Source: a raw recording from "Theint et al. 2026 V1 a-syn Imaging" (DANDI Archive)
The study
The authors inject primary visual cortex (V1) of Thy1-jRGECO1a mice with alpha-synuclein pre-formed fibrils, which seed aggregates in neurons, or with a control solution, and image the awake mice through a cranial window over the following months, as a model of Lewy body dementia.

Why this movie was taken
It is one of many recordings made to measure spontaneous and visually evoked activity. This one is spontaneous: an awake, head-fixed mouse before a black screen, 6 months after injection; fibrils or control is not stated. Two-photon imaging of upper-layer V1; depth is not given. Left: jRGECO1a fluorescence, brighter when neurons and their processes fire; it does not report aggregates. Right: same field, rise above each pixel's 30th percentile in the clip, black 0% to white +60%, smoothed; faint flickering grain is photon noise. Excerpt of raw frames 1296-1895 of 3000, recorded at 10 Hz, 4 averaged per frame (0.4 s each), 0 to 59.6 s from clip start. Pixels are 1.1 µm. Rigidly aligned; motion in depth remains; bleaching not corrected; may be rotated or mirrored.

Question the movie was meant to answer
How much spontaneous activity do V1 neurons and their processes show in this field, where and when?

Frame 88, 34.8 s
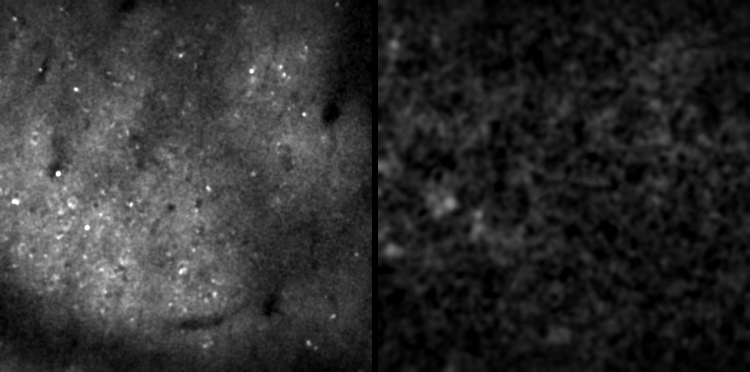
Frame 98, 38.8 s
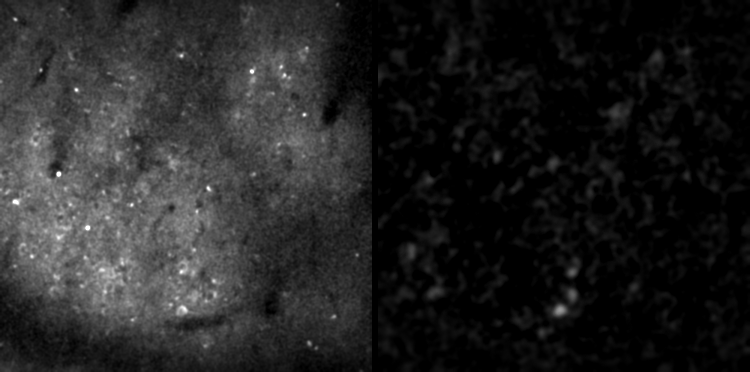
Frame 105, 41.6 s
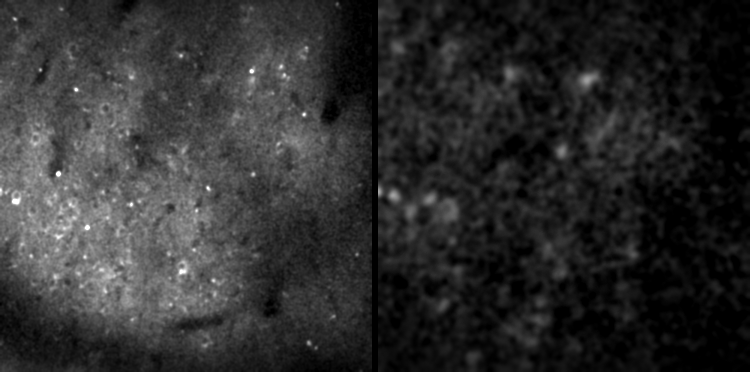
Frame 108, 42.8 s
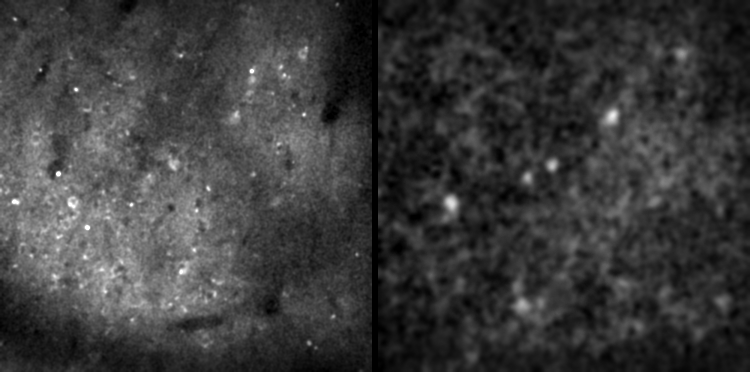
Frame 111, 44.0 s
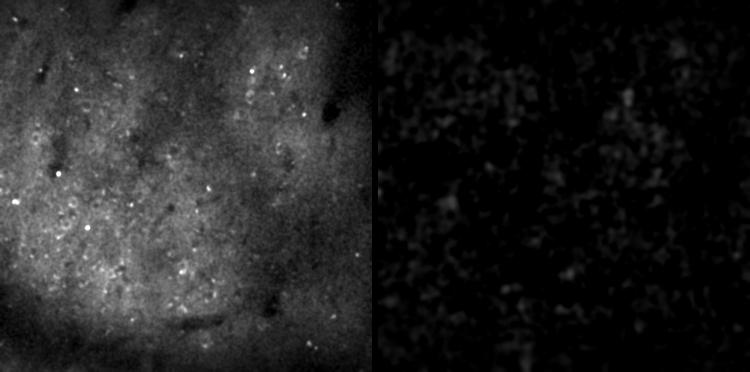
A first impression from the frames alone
A few somata brighten before the surrounding neuropil joins a population event. Seen: at 42.4 s the side-cluster ring and the mid-field cell are already clearly raised while the mesh around the ring is still dark. By 42.8 s the mesh is raised across the whole field. My notes also record a compact mid-field cell bright at 36.0 s, one sample before the mesh jump at 36.4 s. The mid-field cell of 42.4-42.8 s sits where one of the two strongest cells sits at 37.2 s, so the same cell may take part in both events. Established: neuropil signal pools many local and long-range axons and dendrites, so its timing relative to single cells shows how an event is recruited. Inference: these may be early-recruited or leader cells. They could equally be driven by the same input and simply cross the detection level sooner, because a soma gives a larger signal than pooled neuropil. Two events and 0.4 s sampling are very weak support for an order.

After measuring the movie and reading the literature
No general lead of cell bodies over background
In two events in a mouse visual cortex movie a few cell bodies do brighten one 0.4-s frame before the tissue around them, but in none of six movies does this happen more often than chance, so it is not evidence for leader cells, although a small minority of leaders or a faster order could not be tested.

The test that would settle this, 10 Hz frames over the whole recording, could not be run. What follows is in 0.4-s steps from a 60-s excerpt.

The first reader saw a few V1 cell bodies brighten just before the surrounding mesh joined a population event. Locally this is right. With a surround cleaned of all detected cells, the ring-shaped soma is active at 42.4 s (z 5.7) while its annulus is still at 1.0%, reaching 7.6% a frame later; at 36.0 s three of the four somata that start also precede their annulus. It is not right for the whole field: at 42.4 s the lower-right neuropil had already gone from 1.2 to 9.9%, with the upper left following at 42.8 s. The 'upper' cell fired after its surround had risen. One cell, mid-field, starts at the first step of both events.

Does this mean leaders? I asked whether somata precede neuropil more often than chance in six movies (48-222 regions each). Neuropil aligned to soma onsets peaks in the same frame in six of six. Among onsets in locally flat neuropil, 120 of 1051 were followed by a local rise one frame later, in no movie more than shuffled data gives; leads planted in all onsets were detected in six of six. So there is no general 0.4-s lead.

The evidence has limits, and some runs the other way. Leads planted in only half of the onsets in this movie would have passed unnoticed. A looser event list gave p=0.03 here and p=0.038 in the gratings movie; here it drops to p=0.13 when one double-counted event is removed and to p=0.81 without the two nominated events. Global neuropil is higher after soma onsets than before in five of six movies, which slow decay or a partial lead could both give; yet in three of six it already rises one frame before. My earlier same-frame coincidence of 42-58% included soma light and falls to 23-40%.

Best account, about 80%: most co-rise occurs within one step, spread over the field is uneven, and about two soma onsets per frame supply some early cells. Shared drive is an inference. Averaging and the right panel's display can exaggerate a lead; lateral motion did not cause it, and focus change is not fully excluded.

Coherent V1 neuropil tied to cell activity is known (PMC5519560); in striatum neuropil came first (PMC6338468). The source paper could not be read. Treatment is unknown, so nothing here bears on alpha-synuclein.

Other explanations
1. Early-recruited or leader cells: about 7%. For: the mid cell starts at 91 and 107, and three cells precede their annulus at 36.0 s. Against: two events; 3 ROIs lead twice or more vs 1.4 by chance, 97.5th percentile 4. The mid cell is one of the three, and only because 42.8 s counts as a separate event.
2. Visibility: a soma's contrast crosses detection before pooled neuropil. Can add to the main account, about 40%. Against it as the whole story: neuropil elsewhere was visible at 42.4 s, and the ring's clean annulus had not risen at all.
3. Pure coincidence: about 2 soma onsets per frame in main. Compatible with 11 leads vs 13.5 expected outside the two events. Part of the main account.
4. Neuropil leads somata: about 5%. For: global neuropil already rises at lag -1 beyond the null in 3 of 6 movies (main +0.43 vs +0.40, 009 +0.72 vs +0.39, gratings +1.04 vs +0.75; z 4; this compares with the null range for +1). Against: small, and onset thresholds delay soma times.
5. Motion in depth: about 5% for the bright somata. Lateral shifts at most 0.15 px; similarity to the mean image 0.877-0.891 at frames 105-110, median 0.886. But similarity falls as neuropil rises over the clip (r=-0.54), and reaches 0.851-0.865 at frames 92, 94 and 95; a real neuropil rise would do this too, and focus change is not excluded there.

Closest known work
Nearest: PMC5519560 (passages opened). Mouse V1 layer 2/3 two-photon: neuropil is coherent over about 200 µm and correlates with mean cell activity (0.41 at 50 µm in quiet wakefulness), read as shared input. Same: soma-neuropil co-fluctuation in V1. Differs: OGB/GCaMP6s, gratings, noise correlations; no lead analysis in the passages read.

PMC6338468 (passages opened): soma-event-triggered neuropil in striatal cholinergic cells begins 2 s before somata. Same kind of test, opposite order from the claim. Differs: striatum, one-photon microendoscope, GCaMP6s.

PMC8376248 (passages opened): V1 ensembles, with spontaneous activation sequences persisting across days. Orders cells against cells, not against neuropil.

PMC8643497 (not opened): cortical alpha-synuclein model in vivo; disease context only.

Left as new: nothing established; only the untested lead of one cell in two events.

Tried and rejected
- General somatic lead over global neuropil: rejected, 6 of 6 peak at lag 0; planted lead detected.
- General lead over local neuropil: no excess in 6 of 6. The first version used a surround contaminated by the soma; repeated with a clean annulus and graded planted leads.
- A consistent set of leader ROIs: no excess; weak test with about ten events.
- Looser list, p=0.03 in main: depends on the nominated events.
- Lateral motion: excluded at these frames. Focus change: not excluded.
- Dropped from the first draft: 'or slightly after the background' for the somata. Excess soma onsets at lag +1 occur in 2 of 6 movies only.
- Could the processing make it? Averaging hides any order under 0.4 s and can turn a smaller lag into one frame. The 60-s excerpt leaves about ten events. Per-pixel 30th percentile and black at 0% in the right panel make weakly raised neuropil look dark and exaggerate a lead; my traces come from the left panel. Smoothing is spatial only.

